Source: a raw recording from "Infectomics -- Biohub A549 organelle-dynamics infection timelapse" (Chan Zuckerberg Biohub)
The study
Live human A549 lung adenocarcinoma cells carrying a fluorescent organelle reporter are imaged in 3D over time on Mantis, a combined label-free and light-sheet microscope, uninfected or after Zika or dengue virus infection.

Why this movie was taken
It is one of six Zika fields (MOI 5, all in well B2) in a collection that also has 12 uninfected and 12 dengue fields with this marker; it was not chosen for what it shows and may be uneventful. Top panel: light-sheet fluorescence, green = G3BP1, a cytosolic protein that gathers in stress granules. A viral sensor (magenta) is listed, but this well shows only background there, so no channel reports which cells are infected. Bottom panel: label-free phase of the same field, one plane. 22 frames, 27.8 min apart, from 5 h to 14.73 h after infection (taking the archive's 'hours post perturbation' as the first frame); 0.190 µm per pixel. Fluorescence is a projection that may not span the cells' whole depth, shown at gamma 0.7 with fixed contrast; the brightest parts can saturate. Bleaching, drift and focus are uncorrected. Fields of one well can overlap, so they are not independent replicates.

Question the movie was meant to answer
How, if at all, do G3BP1 distribution and cell appearance change over these hours after Zika virus is added?

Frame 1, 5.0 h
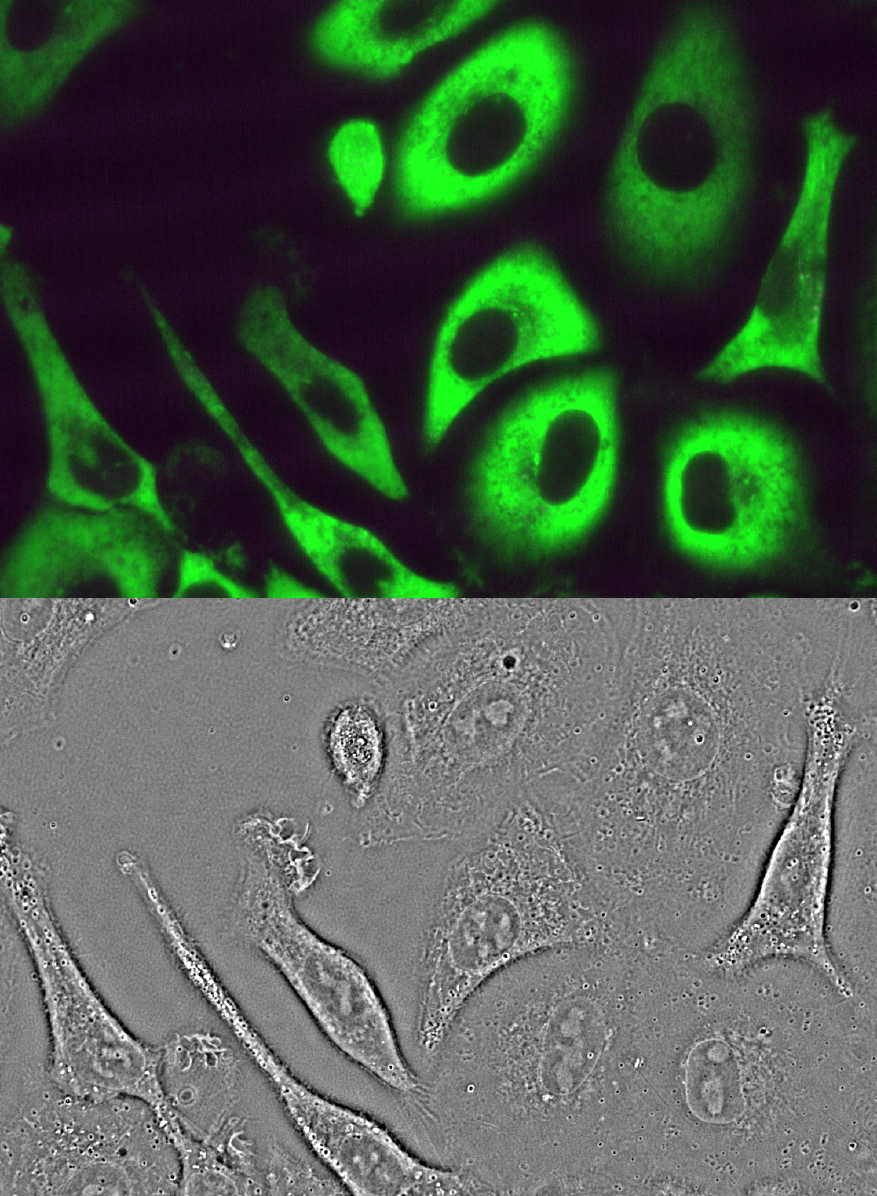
These A549 lung carcinoma cells carry fluorescent G3BP1, an RNA-binding protein that is normally dispersed in the cytosol. When stress stalls translation, typically through eIF2α phosphorylation, mRNAs released from ribosomes bind G3BP1 and drive it to condense into stress granules. Zika, a positive-strand RNA virus that replicates on ER membranes, makes double-stranded RNA that can trigger this response through PKR. In other work, however, flaviviruses often suppress granule assembly and use G3BP1 for their own replication. The movie asks which outcome, if either, appears here, though nothing marks which cells are infected.

At 5 h, when entry and early translation are probably under way in any infected cell, the cells look largely unstressed. G3BP1 fills the cytoplasm and is excluded from nuclei, whose nucleoli stand out in phase. Fine dark mottling probably reflects organelles displacing cytosol. One cell has a small bright spot against its nucleus, but a single focus is not a stress-granule response. Differences in brightness between cells probably combine reporter expression with cell thickness. Broad, flat cells sit among spindle-shaped ones, two of which have ruffled edges beside them, suggesting active motility. One small, compact, granular cell with no visible nucleus may be shrunken or dying, already at the start.

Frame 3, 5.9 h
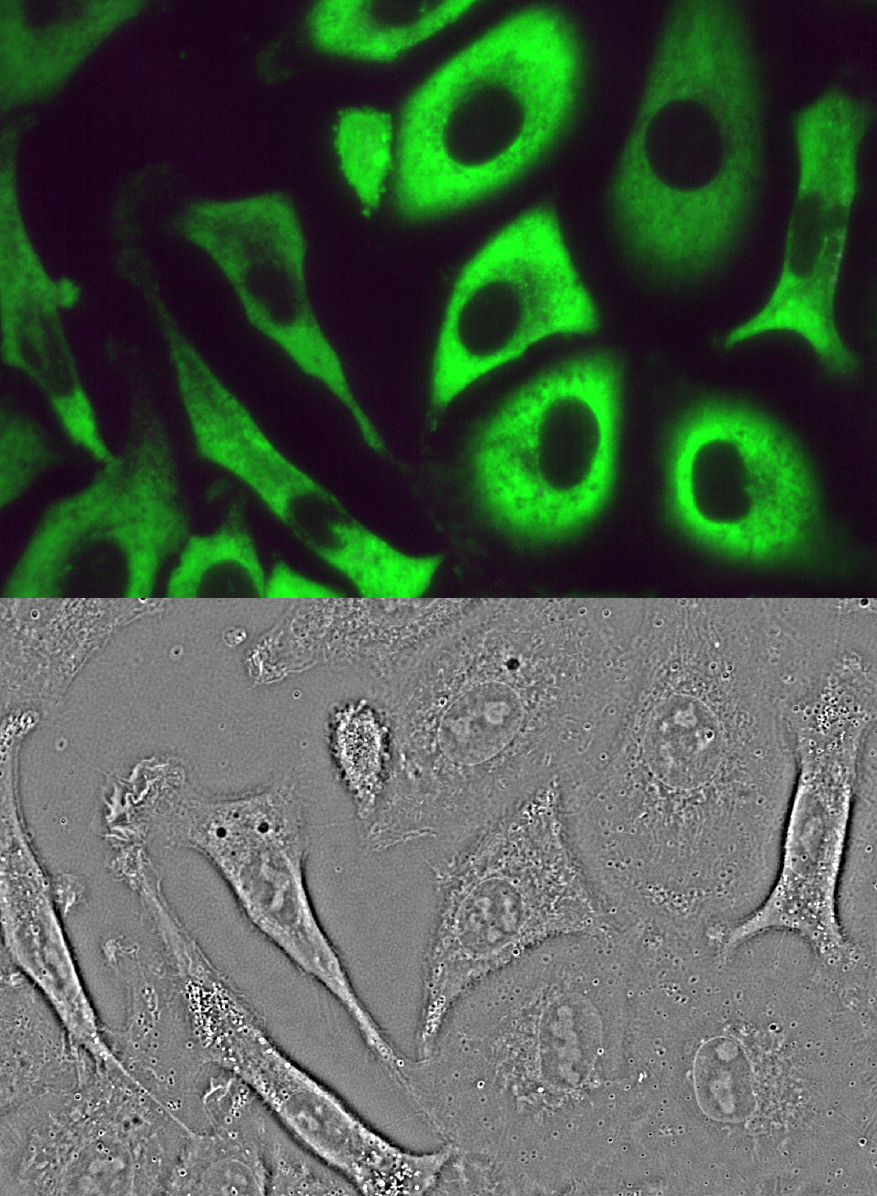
The main activity over this hour is migration, not a general stress response. The central spindle cell crawls toward its ruffled end: its nucleus advances roughly 23 µm, more than its own length, its front spreads into a fan, and its rear draws out into a thin tail. Actin polymerisation probably pushes the front while actomyosin contraction brings the rear along. One, then two dark round vacuoles, each about 2 µm across, appear behind the ruffles; they are probably macropinosomes, fluid trapped when ruffles fold back. The neighbouring long cell thickens its slender process as its body and nucleus move into it, and the leftmost spindle cell also shifts, trailing a fine fibre. The broad cells barely move.

G3BP1 stays dispersed in all but one cell. The compact cell changes shape, gains small marginal protrusions, and from 5.5 h shows bright G3BP1 patches along the side facing its broad neighbour, two of them clear by 5.9 h. They could be condensates, aggregates or folded surface; the cell is close to saturation at 5.0 h, so they may already have been there. It keeps its G3BP1, so its membrane is probably intact. No other cell assembles a field of granules, which cannot separate uninfected cells from early or granule-suppressing infection.

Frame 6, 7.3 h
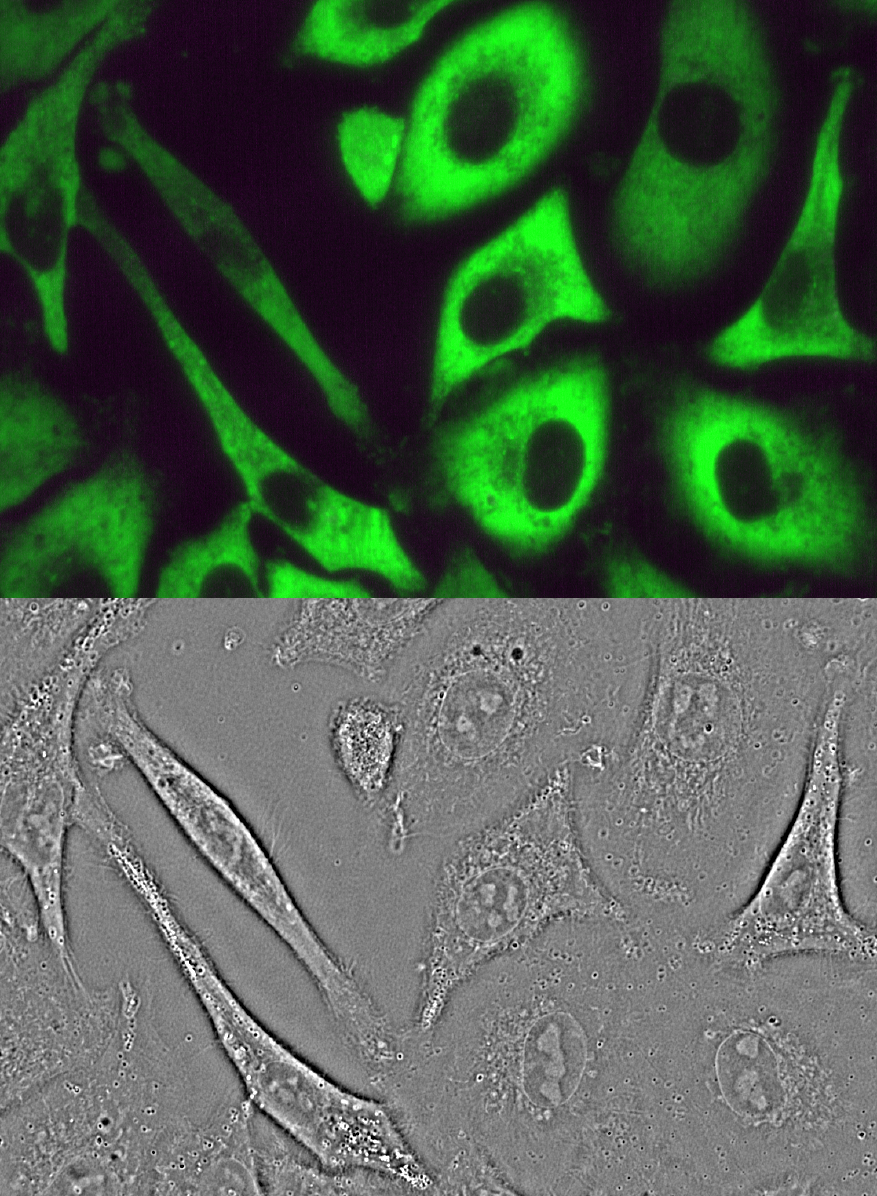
The motile cells are re-polarising rather than continuing steadily forward, and there is still no general stress-granule response. By 6.4 h the central spindle cell has lost its fan-shaped front and narrowed. Its nucleus then almost stops while the former tail broadens into a thin lamella, so the two ends probably now compete for actin assembly and adhesion. Its pair of large vacuoles is gone by 6.4 h: one of nearly the same size lies in the ruffled tip and only smaller ones remain near the nucleus, as expected if macropinosomes move, shrink or fuse. The cell at the opposite side polarises: its nucleus moves into a broad base, leaving a tapered process behind. The leftmost cell sends a new process upward.

The compact cell withdraws its marginal protrusions by 7.3 h and keeps its G3BP1. It can still remodel its surface, which argues against membrane rupture but not against a slow death. Its bright patches outlast this smoothing and now number about three, so marginal protrusions alone do not explain them.

Elsewhere G3BP1 remains dispersed, with only sparse juxtanuclear specks that do not build up. A dim patch beside one broad cell's nucleus probably marks clustered organelles excluding cytosol; viral membranes cannot be distinguished here.

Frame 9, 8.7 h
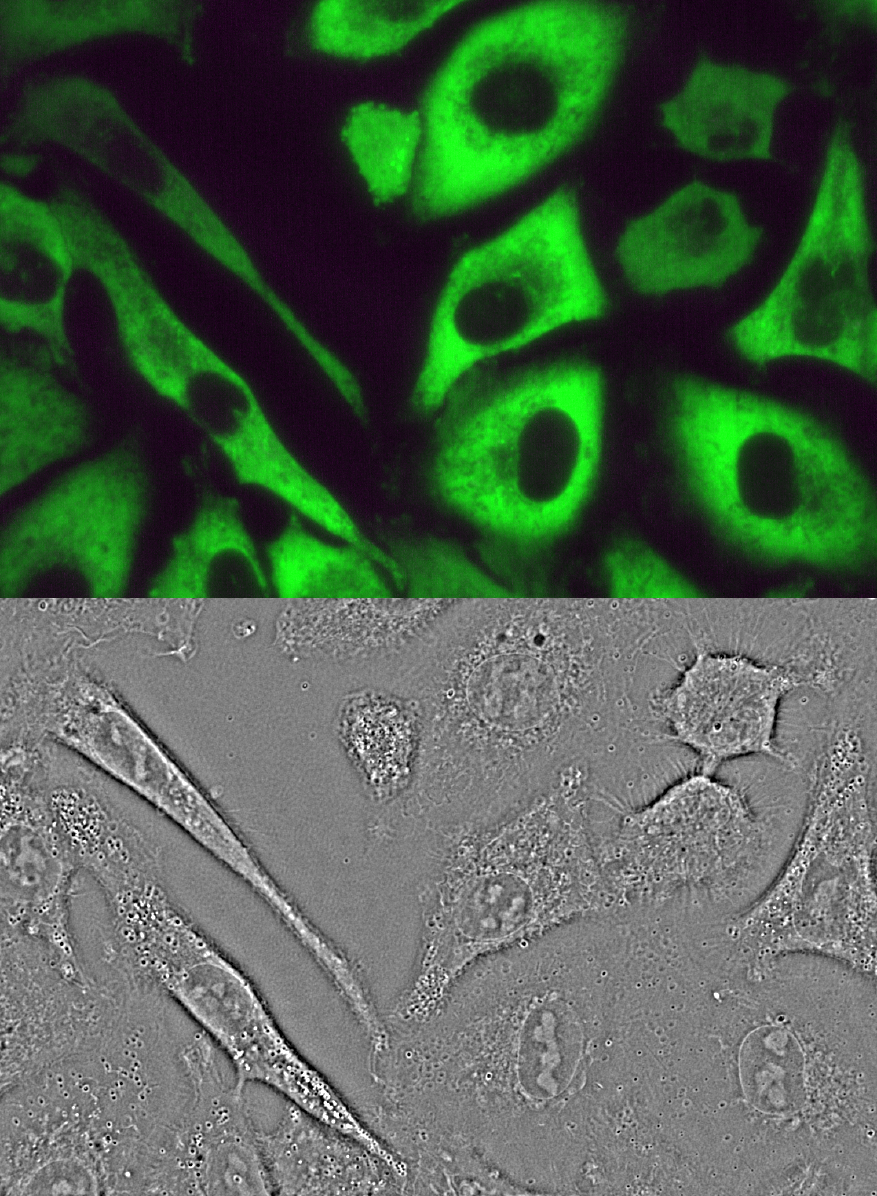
A broad, dim cell divides, and G3BP1 stays granule-free through it. At 7.8 h this cell is still flat with an intact nucleus. By 8.2 h it has rounded up on retraction fibres, and G3BP1 fills it except for a band across its middle, probably chromosomes at the metaphase plate. The nuclear envelope has therefore probably broken down, mixing cytosol into the nuclear space. By 8.7 h two daughters lie on either side of that plane, joined by a thin bridge, already respreading and excluding G3BP1 from small new nuclei. This cell at least is not arrested in the cycle, but its infection status is unknown.

Both long spindle cells now move toward the leftmost cell. Their nuclei advance that way, their leading ends broaden and their opposite ends narrow into tails, so competition between the ends has resolved. The compact cell regains small marginal projections and spreads to about 220 µm², which argues against a shrinking, dying cell. Its few bright patches persist near the same edge as smaller, rounder spots, more like condensates or aggregates than folds. Elsewhere G3BP1 remains dispersed.

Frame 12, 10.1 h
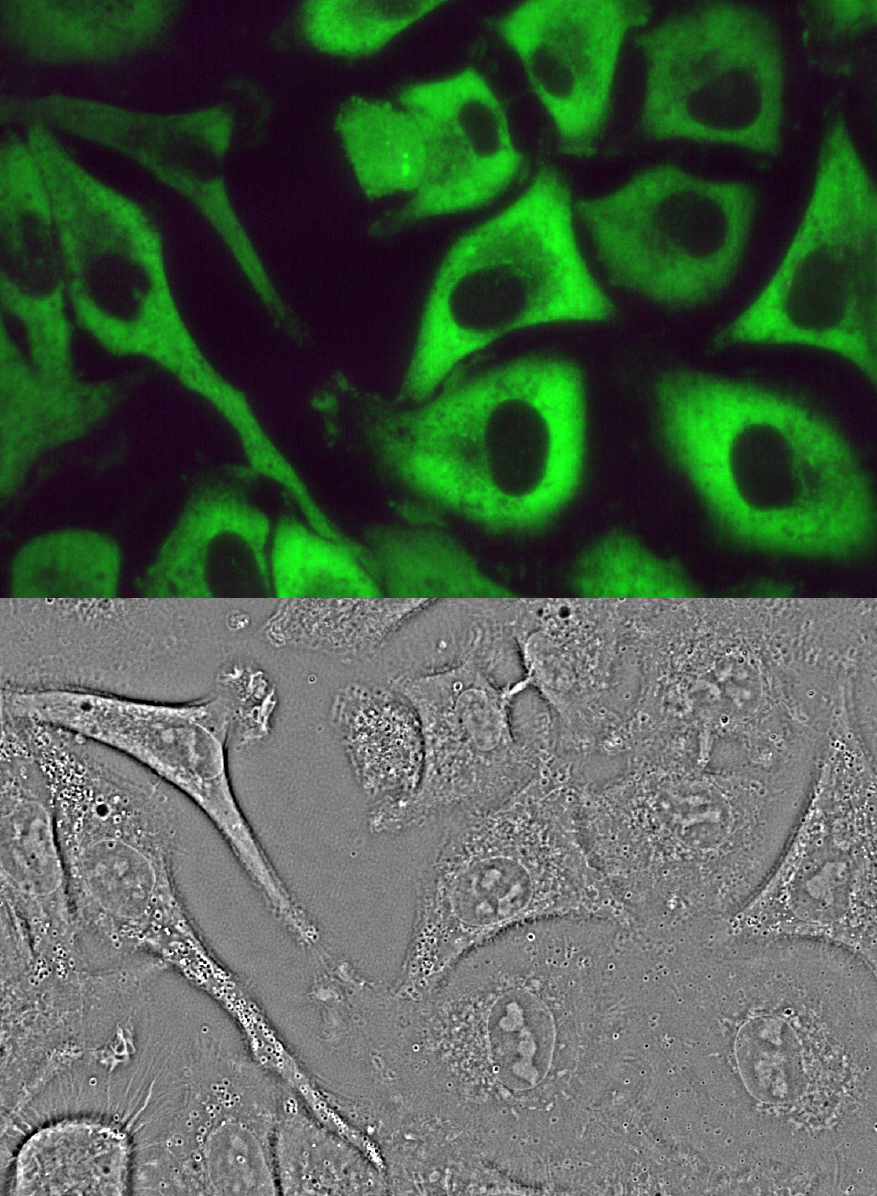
The population keeps cycling: a second cell divides and a third rounds up, still without granules. The bright broad cell beside the compact cell is flat at 9.2 h. By 9.6 h it has rounded on retraction fibres and G3BP1 fills the former nuclear space, consistent with nuclear envelope breakdown. By 10.1 h its two daughters have respread with new nuclei, joined by a thin bridge. Its dimmer look when round probably reflects a taller cell only partly captured by the projection, since the daughters are bright again. At the lower left, another cell has rounded with no visible nucleus, probably entering mitosis. The earlier daughters are now flat, with enlarged nuclei.

The upper spindle cell ruffles at the corner near its nucleus at 9.2 h, has pulled back its long tail by 9.6 h, then ruffles at that corner again while the tail process partly re-extends, so neither end dominates yet. A broad cell also opens a ruffled protrusion toward that process.

The compact cell has spread further, to about 270 µm² by 9.6 h. Its few bright specks persist while its margin spikes and smooths, making surface folds less likely; small granules or aggregates are possible, in that cell only.

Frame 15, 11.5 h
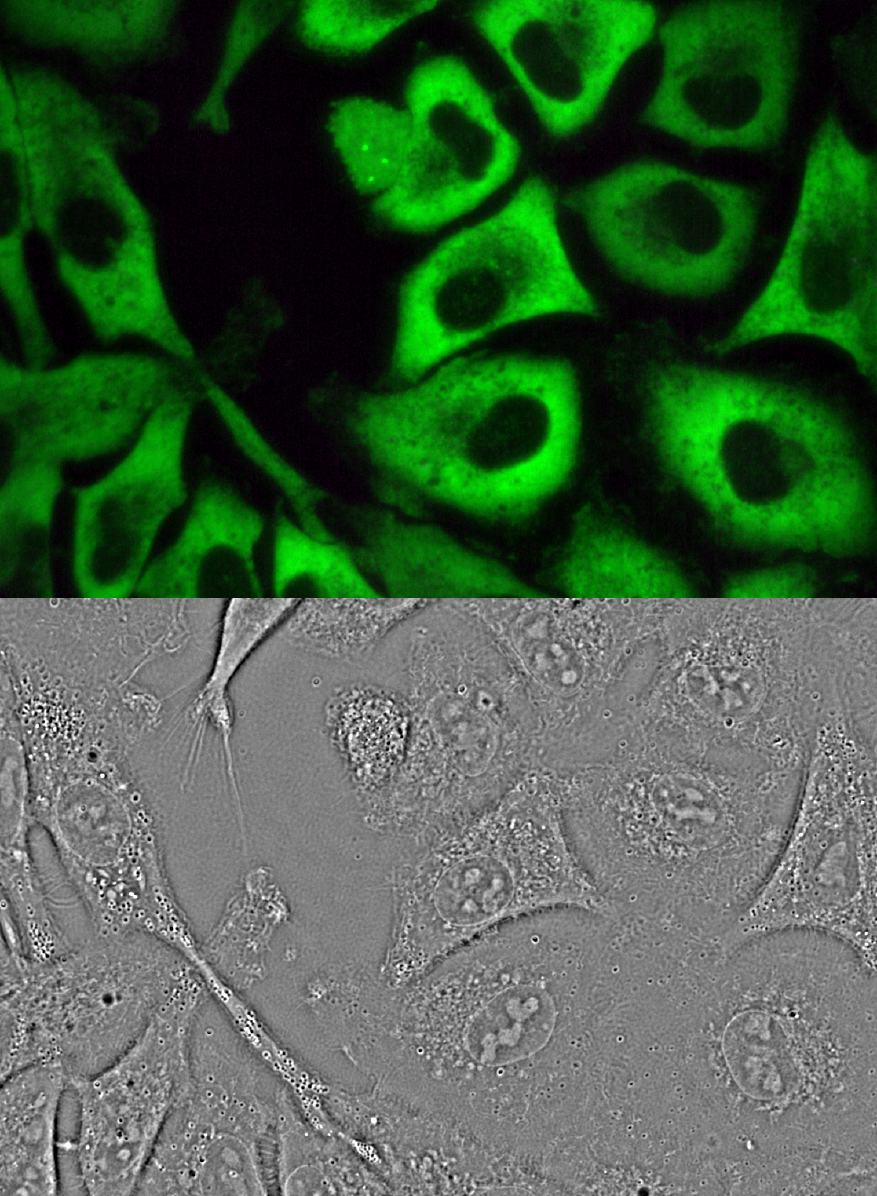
The third division finishes, so three mitoses have now gone through without stress granules. At 10.6 h the rounded lower-left cell has a granular, blebbing surface with G3BP1-containing lobes beside it, probably cortical blebbing during cytokinesis. By 11.0 h two daughters with new nuclei have spread there, still joined by a bridge at 11.5 h. The first pair's bridge is reduced to a bright dot by 10.6 h, probably a midbody remnant. The bridge of the second pair is no longer visible from 11.0 h, consistent with abscission, and their nuclei enlarge; the one beside the compact cell becomes indented.

The upper spindle cell pulls in its leftward process by 10.6 h and crawls out of the field, reversing its earlier direction and leaving a tail on retraction fibres. A faint ruffled sheet grows beside the other spindle cell's process, either its own side protrusion or its neighbour's lamella passing beneath.

The compact cell's specks shift but stay few, which still favours small aggregates or granules. Elsewhere G3BP1 remains dispersed, which could mean no infection, or infection that has not triggered granules.

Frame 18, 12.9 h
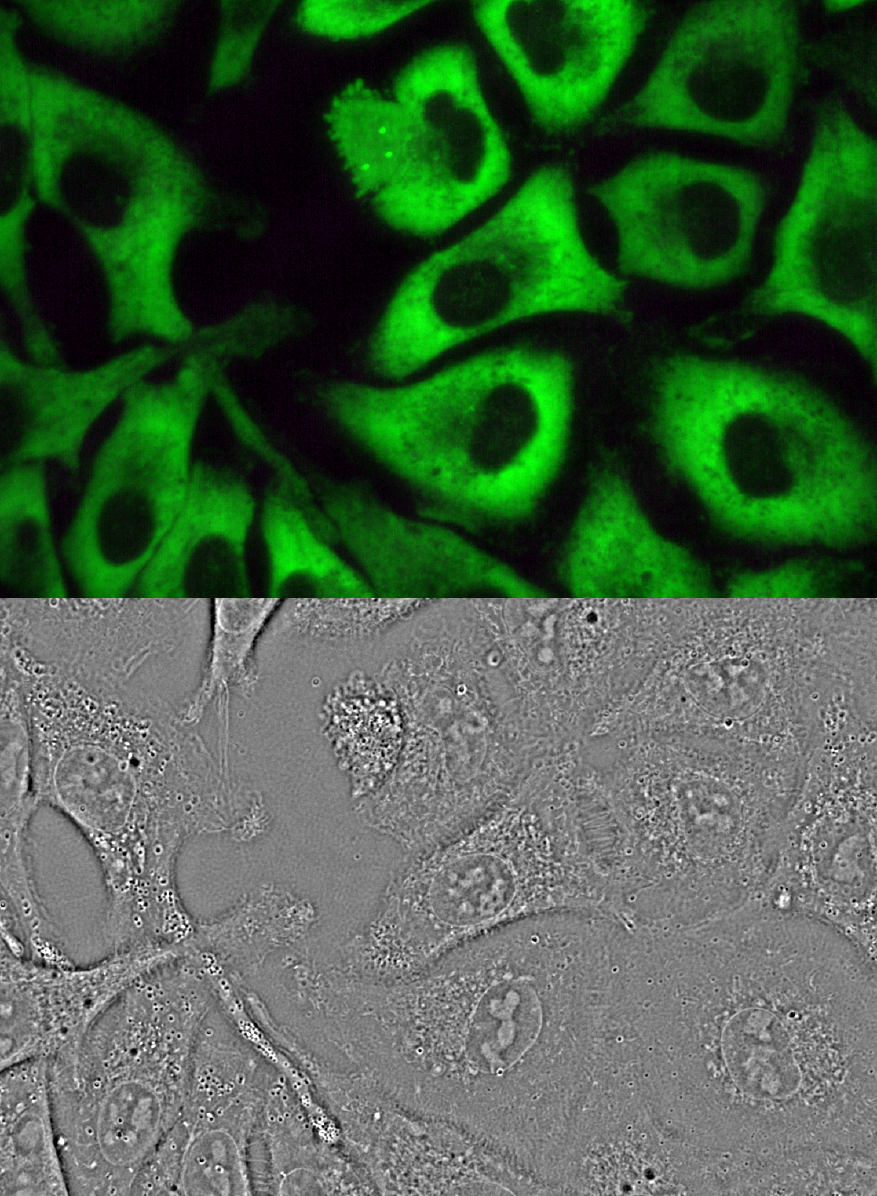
The cells are still exploring and re-polarising, without a stress-granule response. The faint ruffled sheet proves to be the lower-left neighbour's lamella: by 11.9 h it is continuous with that cell beneath the spindle cell's process and fans out close to the bright broad cell. It then pulls back by 12.4 h and its parent narrows. Contact inhibition of locomotion could explain this, but firm contact is not clear and ruffles also collapse spontaneously.

The spindle cell above it shortens its long process and ruffles sideways into open space, so protrusion probably shifts between competing sites. The cell that left the field stretches its tail into a long thread, then withdraws it by 12.9 h as its body comes back into view. No new mitosis appears. The third pair no longer shows a continuous bridge; a bright dot, probably the midbody remnant, sits at one daughter's edge at 12.4 and 12.9 h, consistent with abscission.

The compact cell keeps its spiky margin and few persistent specks without filling with granules. Elsewhere G3BP1 remains dispersed at nearly 13 h, compatible with no infection or with granule-free infection.

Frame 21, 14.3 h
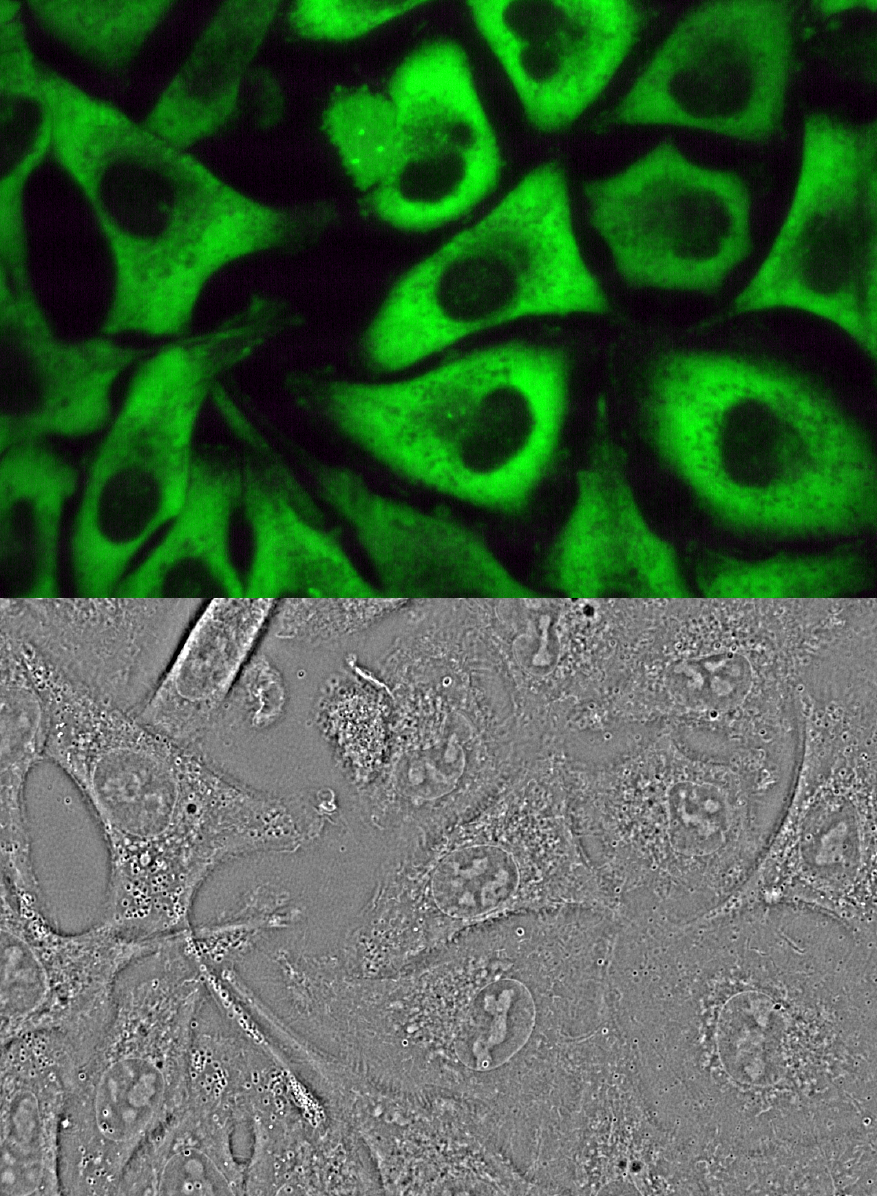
The cells keep migrating, and G3BP1 still shows no general stress-granule response past 14 h. The left spindle cell's competition between ends resolves: its side protrusion lengthens and fills with cytosol as the nucleus shifts toward it, so this branch probably now leads. The lower-left neighbour's lamella keeps shrinking to a thin process. By 14.3 h the cell just below, a daughter of the third division, pushes a streaky lamella into the same gap; about three hours after birth it is polarised and protruding, and open space apparently still permits it. The cell that had left crawls back along the spindle cell's flank, first as a thin process, then as a thick body with its nucleus in view.

The broad cell beside the compact one, a daughter of the second division, reshapes its indented nucleus, which becomes a rounder profile lower in the cell with a small G3BP1-free spot above it. That could be a nuclear lobe, micronucleus or vacuole. A few faint G3BP1 specks lie beside it. The compact cell's margin smooths while its few specks persist, still without multiplying. Neither uninfected cells nor granule-free infection is excluded.

